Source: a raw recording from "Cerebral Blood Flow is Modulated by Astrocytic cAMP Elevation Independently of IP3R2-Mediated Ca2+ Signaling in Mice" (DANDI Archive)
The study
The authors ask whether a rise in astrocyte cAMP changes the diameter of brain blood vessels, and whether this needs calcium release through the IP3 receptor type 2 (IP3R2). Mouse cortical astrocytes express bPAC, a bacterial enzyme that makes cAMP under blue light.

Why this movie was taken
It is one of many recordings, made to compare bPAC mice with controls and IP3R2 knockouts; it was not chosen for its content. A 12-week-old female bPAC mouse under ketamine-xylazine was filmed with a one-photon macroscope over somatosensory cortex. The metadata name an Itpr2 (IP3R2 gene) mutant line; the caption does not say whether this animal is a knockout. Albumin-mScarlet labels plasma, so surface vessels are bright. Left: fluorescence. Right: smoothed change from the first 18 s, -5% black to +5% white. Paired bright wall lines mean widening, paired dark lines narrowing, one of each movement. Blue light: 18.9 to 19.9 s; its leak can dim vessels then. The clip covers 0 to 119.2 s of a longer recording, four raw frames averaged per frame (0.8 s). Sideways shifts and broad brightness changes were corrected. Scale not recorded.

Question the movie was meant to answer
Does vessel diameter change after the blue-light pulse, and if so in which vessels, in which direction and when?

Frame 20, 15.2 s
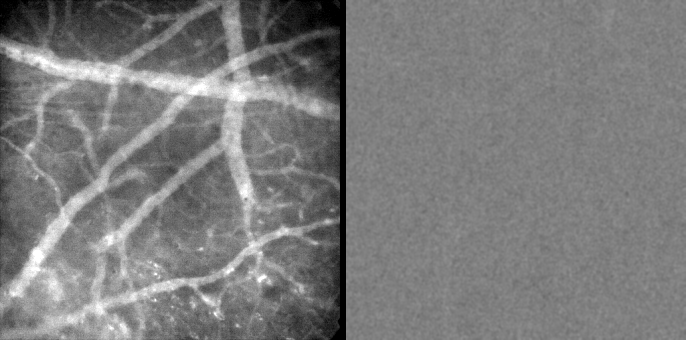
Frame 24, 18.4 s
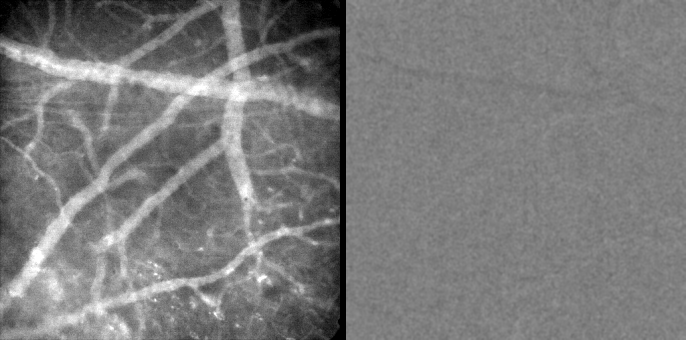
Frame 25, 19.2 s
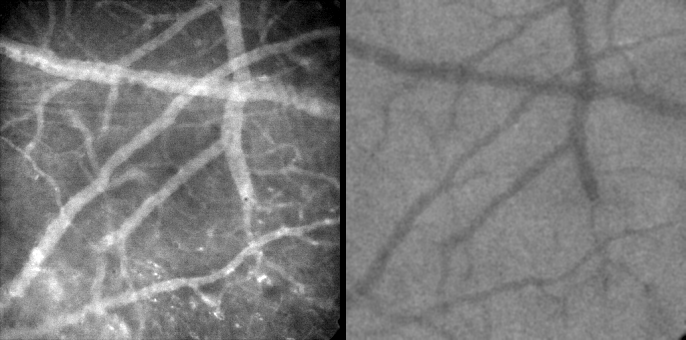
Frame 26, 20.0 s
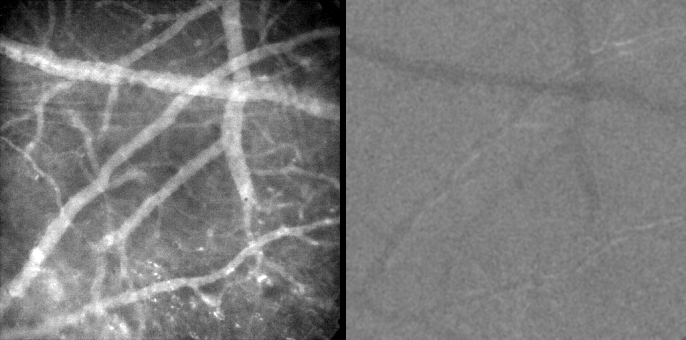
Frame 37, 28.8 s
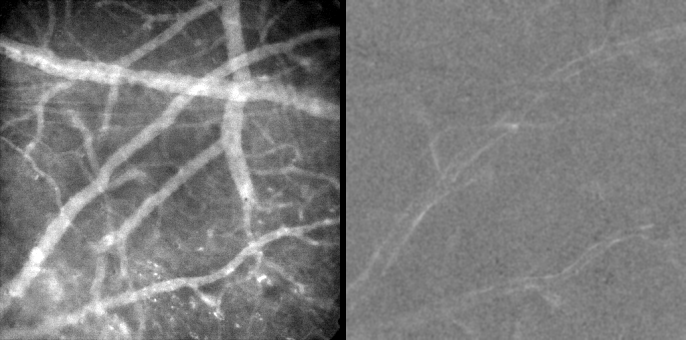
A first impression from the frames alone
Arteries step wider about a second after light onset, then hold before a second widening. Seen: patchy bright edges appear in the first frame after the pulse (20.0 s) and remain at 23.2 s. The notes measured a 3 to 5% step that held to about 24 s, with continuous paired walls only from about 27 s. Known: astrocyte cAMP must act through further steps before muscle relaxes, and blue light alone can dilate surface arterioles (PMC5290324). Inference: the first step may be a different mechanism (direct light on muscle, heat, or a very fast astrocyte signal) from the second. If so, averaging the two would misassign the cAMP response.

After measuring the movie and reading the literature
Arteries widen at light, perhaps in two stages
In one recording of one mouse, two brain-surface arteries widened by about 3% around a blue flash, paused for some four seconds and widened further, but they were already pulsing and widening before the flash, so two separate stages are not proven.

Two tests this claim needs could not be run: width fits at the original 0.2 s rate, and the same light in bPAC-negative mice with clear arteries. What follows is one event in two arteries of one movie.

The first reader saw arteries widen just after the flash, pause, then widen again. That sequence is in the pixels. The artery mean goes from 1.2% above its pre-light width at 18.4 s to 4.1% at 20.0 s, holds or sags to 3.3% by 24 s, then climbs to about 9% by 34 s and 17% at the end. The mean's jump exceeds all 143 other increments, though this is so in only two of five segments, and the lower oblique segment moves one wall only. Three veins do not follow; the broad horizontal vein is too noisy to judge. Injected dimming, offset, clipping or blur changes fitted width by at most 0.66%, so optics do not explain it. Four-frame averaging could sharpen a ramp and blurs the onset by about a frame.

What the reader did not mention is that these arteries were already pulsing together and had been widening since about 15 s. A repeat of the earlier troughs, near 6 and 15 s, would fall near 24 s, where the pause sags. A smooth dilation plus such oscillation matched the jump in 9-16% of simulations, and the lift over six frames in 37-58%. A step at the light nevertheless fits better than that noise usually allows (p 0.013-0.026). The tests disagree, so I lean narrowly to vasomotion plus one smooth dilation (50%) over a separate step (43%).

None of five other movies repeats the step and hold. Three of 18 segments there show small excesses of 0.4-1.0%, two of them in the control; the same animal's other field shows none. Vessel types there are unverified, so this is weak evidence either way.

Cause is untested. Light alone dilates arterioles, but not veins, in opsin-free mice under this anaesthetic (PMC5290324), so even a genuine first stage would have a known candidate; the light dose here is unrecorded. Two-stage arteriole dilation is known for sensory stimulation (PMC9780254). The source paper could not be found, so whether it plots this is unknown. At most, two stages after one flash in a bPAC mouse would be new. Repeated 5 Hz trials sorted by vasomotion phase, with bPAC-negative littermates, would decide it.

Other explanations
1. A distinct light-timed step, then a second dilation (about 43%). For: p 0.013-0.026 as above; step plus rise plus oscillation has lower AICc than single rise plus oscillation in 5 of 5 segments, but its residuals stay correlated (0.11-0.51), so AICc overstates this; 0 of 200 AR(2) runs matched the step size, but that fit forces the second rise after 20 s. Baseline sinusoid predicts a fall at 20.8-23 s, leaving about 4-5%, with phase poorly known. Against: jump p 0.09-0.16; without an oscillation term the lower-right segment prefers a single rise (AICc 23.5 vs 28.4); no repeat. Cause untested: direct light on muscle, heat, rapid cAMP effect or other.
2. Imaging, leak or processing artefact (about 5%). Injecting dimming, offset, clipping or blur into vessel profiles changes fitted width by at most 0.66%, while a true 3% widening reads 2.96-3.24%. It can explain the pulse frame, not 20.8-24 s. Averaging cannot produce a width change over five frames but makes onset uncertain by about a frame and could sharpen a ramp into a step.
3. Tissue movement (about 2%): centre shift is small and no dark wall pairs a bright one; the one-wall lower-oblique change is not explained.

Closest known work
Nearest opened: PMC5290324 (passages). Light alone lowers smooth-muscle calcium and dilates surface arterioles, not veins, in opsin-free mice under ketamine-xylazine. Same: anaesthetic, blue light, arteries. Differs: fibre-delivered light, no bPAC, no later second stage in the passages read.
PMC10487464 (passages opened): same plasma label; opsin-free awake mice dilated 17.9% (maximum in the first 10 s) after LED, attributed to visual startle, direct light not excluded; 1 s, 1 mW under urethane gave no change. Differs: awake, Gq opsin, transient.
PMC9780254 (passages opened): two-stage arteriole dilation during 30 s whisker stimulation; only the later needs astrocyte calcium. Differs: sensory drive, awake.
PMC12715225 (not opened; search abstract only): vasomotion near 0.1 Hz driven by the arterial tree in anaesthetised rats.
Left as new: at most, two stages after one flash in a bPAC mouse, if they are separate.

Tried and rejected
My first draft put a separate step at about 60%; simulations run afterwards matched the jump in 9-16% of runs, so it was lowered. Late-change wall template across movies was not used: spontaneous brightness changes in 189, 168 and 144 confound it. In the main movie that template does show a hold (4.9-5.4 at 20.0-24.0 s). Baseline-sinusoid extrapolation is weak (2-3 cycles; period estimates 7.25-10.2 s depending on fit). Plain AICc comparison is overconfident because residuals are correlated. The pulse frame was left out of model fits and step tests. Not run for lack of data: 0.2 s fits, repeated trials in this field, bPAC-negative animals with clear arteries, genotype comparison.

